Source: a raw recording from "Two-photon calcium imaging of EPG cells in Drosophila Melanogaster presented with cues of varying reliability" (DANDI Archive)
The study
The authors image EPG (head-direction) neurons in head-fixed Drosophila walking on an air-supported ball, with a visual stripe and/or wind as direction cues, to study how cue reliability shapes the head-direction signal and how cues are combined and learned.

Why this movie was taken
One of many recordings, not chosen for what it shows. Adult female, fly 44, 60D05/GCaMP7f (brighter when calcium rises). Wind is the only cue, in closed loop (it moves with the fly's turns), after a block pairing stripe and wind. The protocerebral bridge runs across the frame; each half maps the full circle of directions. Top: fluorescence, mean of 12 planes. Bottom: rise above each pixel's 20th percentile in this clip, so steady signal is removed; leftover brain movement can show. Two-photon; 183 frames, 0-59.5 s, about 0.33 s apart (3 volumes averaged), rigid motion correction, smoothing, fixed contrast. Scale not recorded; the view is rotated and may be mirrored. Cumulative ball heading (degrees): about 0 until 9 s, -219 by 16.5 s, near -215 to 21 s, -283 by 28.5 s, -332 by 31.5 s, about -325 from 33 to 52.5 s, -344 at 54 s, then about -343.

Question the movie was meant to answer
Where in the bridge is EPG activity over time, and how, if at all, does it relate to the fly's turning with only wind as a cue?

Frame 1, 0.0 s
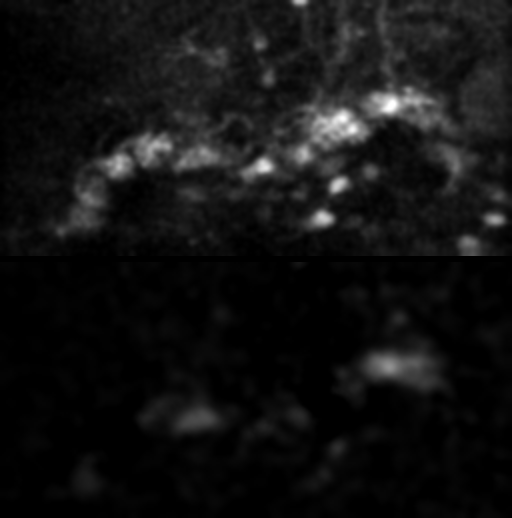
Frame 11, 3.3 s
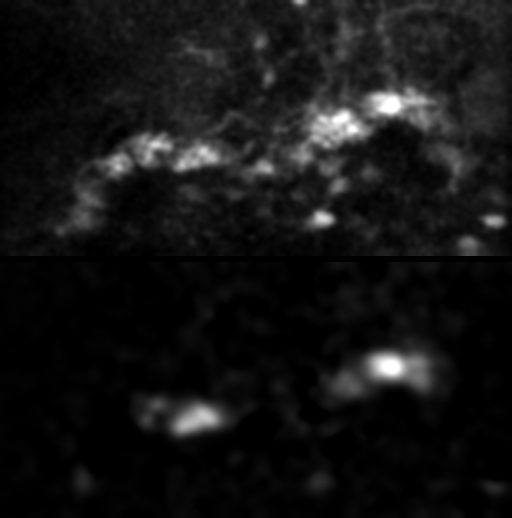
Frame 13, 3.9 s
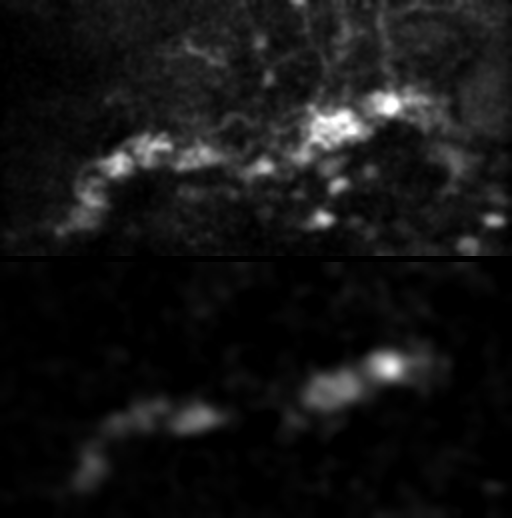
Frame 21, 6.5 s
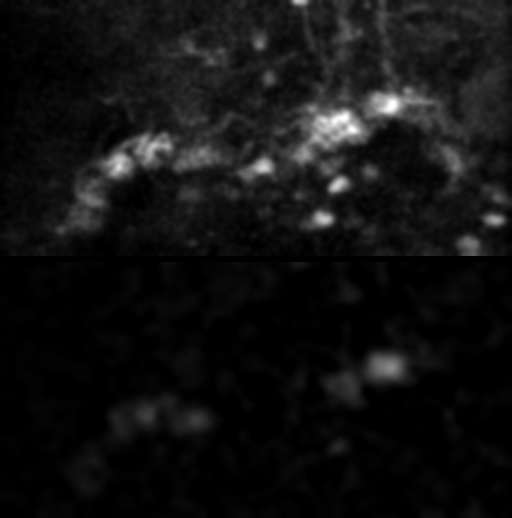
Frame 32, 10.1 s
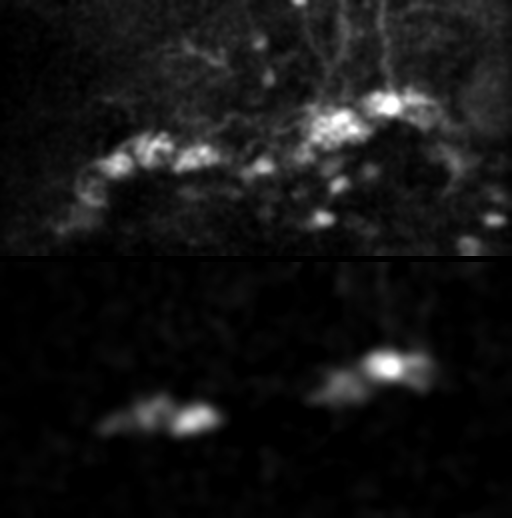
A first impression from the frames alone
The bump goes out and back over the same arc while the fly nearly completes a full rotation (no net winding). In the frames, activity occupies a starting zone, then a second zone, then the starting zone again. The sites on the other route (the lateral end of the stronger half and the midline end of the other) stay near baseline throughout. Ball heading accumulates about -344 degrees in one direction. An integrator of turning should go once around the ring. Inference: in this clip the signal follows something that goes out and returns. One possibility is a folded wind variable, such as one that separates near from far wind angles but confuses the two sides, so that rotation through a full circle produces an out-and-back signal. An unambiguous wind map reached by a jump and then tracked normally would give the same endpoints, so the two must be separated with more rotations.

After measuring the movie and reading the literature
Fly compass jumps across, then turns back normally
In one fly guided only by wind, during one nearly full turn, the brain compass signal did not travel out and back along one path: it faded at one place while appearing at a nearly opposite one, then moved back in the direction expected for its turning.

The tests that would settle the cause could not be run: wind nozzle angle and further full turns from this block are not available. What follows is one transition out and one back, in one fly.

EPG neurons hold a bump of activity whose place in the bridge reports heading. With only wind as a cue the fly turned about -343°, and the reader saw the bump go out and back with no net circuit, suggesting a folded code for wind.

The two zones are real. The bump sits near phase 171-179°, then 26-6°, then returns to 163-176°. Sampled drift is at most 0.3 px. Glomeruli on the other route stay low here but mostly light up strongly in the same fly's stripe recording, so they are in view.

The path is the weak point. I asked whether each transition frame could be built from the two end patterns alone. On the outward leg it can, with R² at least 0.98 and both sites active together around 12.8 s. On the return it cannot: R² drops to 0.58 and the inner arc lights up, as for a moving bump. On the unbinned bridge line the minima are 0.96 and 0.53; two stripe sweeps give 0.65 and 0.45, and a quick stripe step gives 0.90. A sweep faster than about 0.3 s, blurred by frame averaging, cannot be told from a jump. A jump between nearly opposite points has no direction, so zero winding reflects the unwrapping rule.

In the stripe movie the bump advances as heading falls. The return leg has that sign. Over the first 34 s a unit-gain compass gives 0.79, against 0.65 for the best reversed gain, although over the whole clip the signs score 0.72 and 0.70. The end points thus fit a compass that lagged, changed place, then tracked.

Against this, a fold with more free parameters reaches 0.84. The bump also wandered over 132-207° with almost no turning at 0-9 s and slipped backward from 38° to 2° at 14-21 s, so sticky sites remain possible. But a smooth fold predicts a sweep outward, which was not seen. One of one other wind-only flies with a full turn wound, +494° for -528°; the same fly wound with the stripe; a third movie was uninformative.

The paper reports wind encoding as accurate on average as stripe encoding; I found no account there of single jumps or winding. Resets after visual cue shifts are known, and EPG wind responses are described as map-like. New, at most, is one large jump without an imposed cue shift. That wind caused it is inference.

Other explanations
1) Folded wind map (near/far, sides confused), about 12%. FOR: by position a three-parameter fold fits slightly better than the one-parameter compass (0.84 v 0.79). AGAINST: a smooth fold predicts backward movement through the inner arc from the start of the turn; a crossfade was seen instead. 1 of 1 other wind-only flies with a full turn wound 1.4 turns. The paper reports similar average encoding accuracy for wind and stripe.
2) Compass switching between two preferred, sticky sites with poor tracking, about 15%. FOR: only A and B are strongly occupied; phase wanders and slips without turning; the stripe clip also steps quickly into B at 13-15 s. AGAINST: that stripe step leaves a positive outer-arc residual (0.11), and the return is a graded sweep.
3) Very fast sweep (≤0.3 s) by either route, about 10%. FOR: 0.33 s averaging and indicator decay would blur it; simulation cannot reject it. AGAINST: A persists while B grows over about 1-1.5 s.
4) Movement, saturation, missing planes: effectively excluded.
PROCESSING: projecting 12 planes could hide depth but not create activity moving between bridge positions. Averaging three volumes could turn a sweep under 0.3 s into an apparent crossfade, but not one lasting ≥0.6 s in the simulation. The 60 s excerpt was picked for turning, holds one turn and cannot show whether this is typical.

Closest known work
NEAREST: PMC12321575 (opened): same data set; the bump tracks heading with wind as cue; gives offset statistics, not this transition. PMC5440168 (opened, matched passage): states that cue jumps can reset the bump (citing Seelig & Jayaraman 2015, Kim 2017); same kind of reset, but caused by the experimenter and visual. PMC7793622 (opened, matched passages): states that EPG neurons hold a map-like representation of wind direction (citing Okubo 2020), while ventral P-FN cells prefer about 45° left or right; argues against a folded EPG map as a rule. PMC10060160 (opened, matched passages): mouse head-direction cells reset fast or slowly after a cue shift; different animal and trigger. Not available to open: PMC7507644, PMC8115876, PMC4704792, PMC7753972. LEFT AS NEW: one large crossfade-type jump with no experimenter-made cue shift, in closed-loop wind, in one fly; a single example, cause unknown.

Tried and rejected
Out-and-back travel over one arc (rejected by template mixing with moving-bump controls; repeated on the unbinned line). Hidden, unimaged or high-baseline glomeruli (baselines). Drift and saturation. Alternative normalisations leave the net near zero. Lags of 0-2 s barely change the compass fit (0.79-0.80). Whole-clip accuracy did not separate the signs: 0.72 normal v 0.70 reversed; the separation appears only when gain is scanned over the first 34 s. Fly 33 as a further wind test: uninformative.

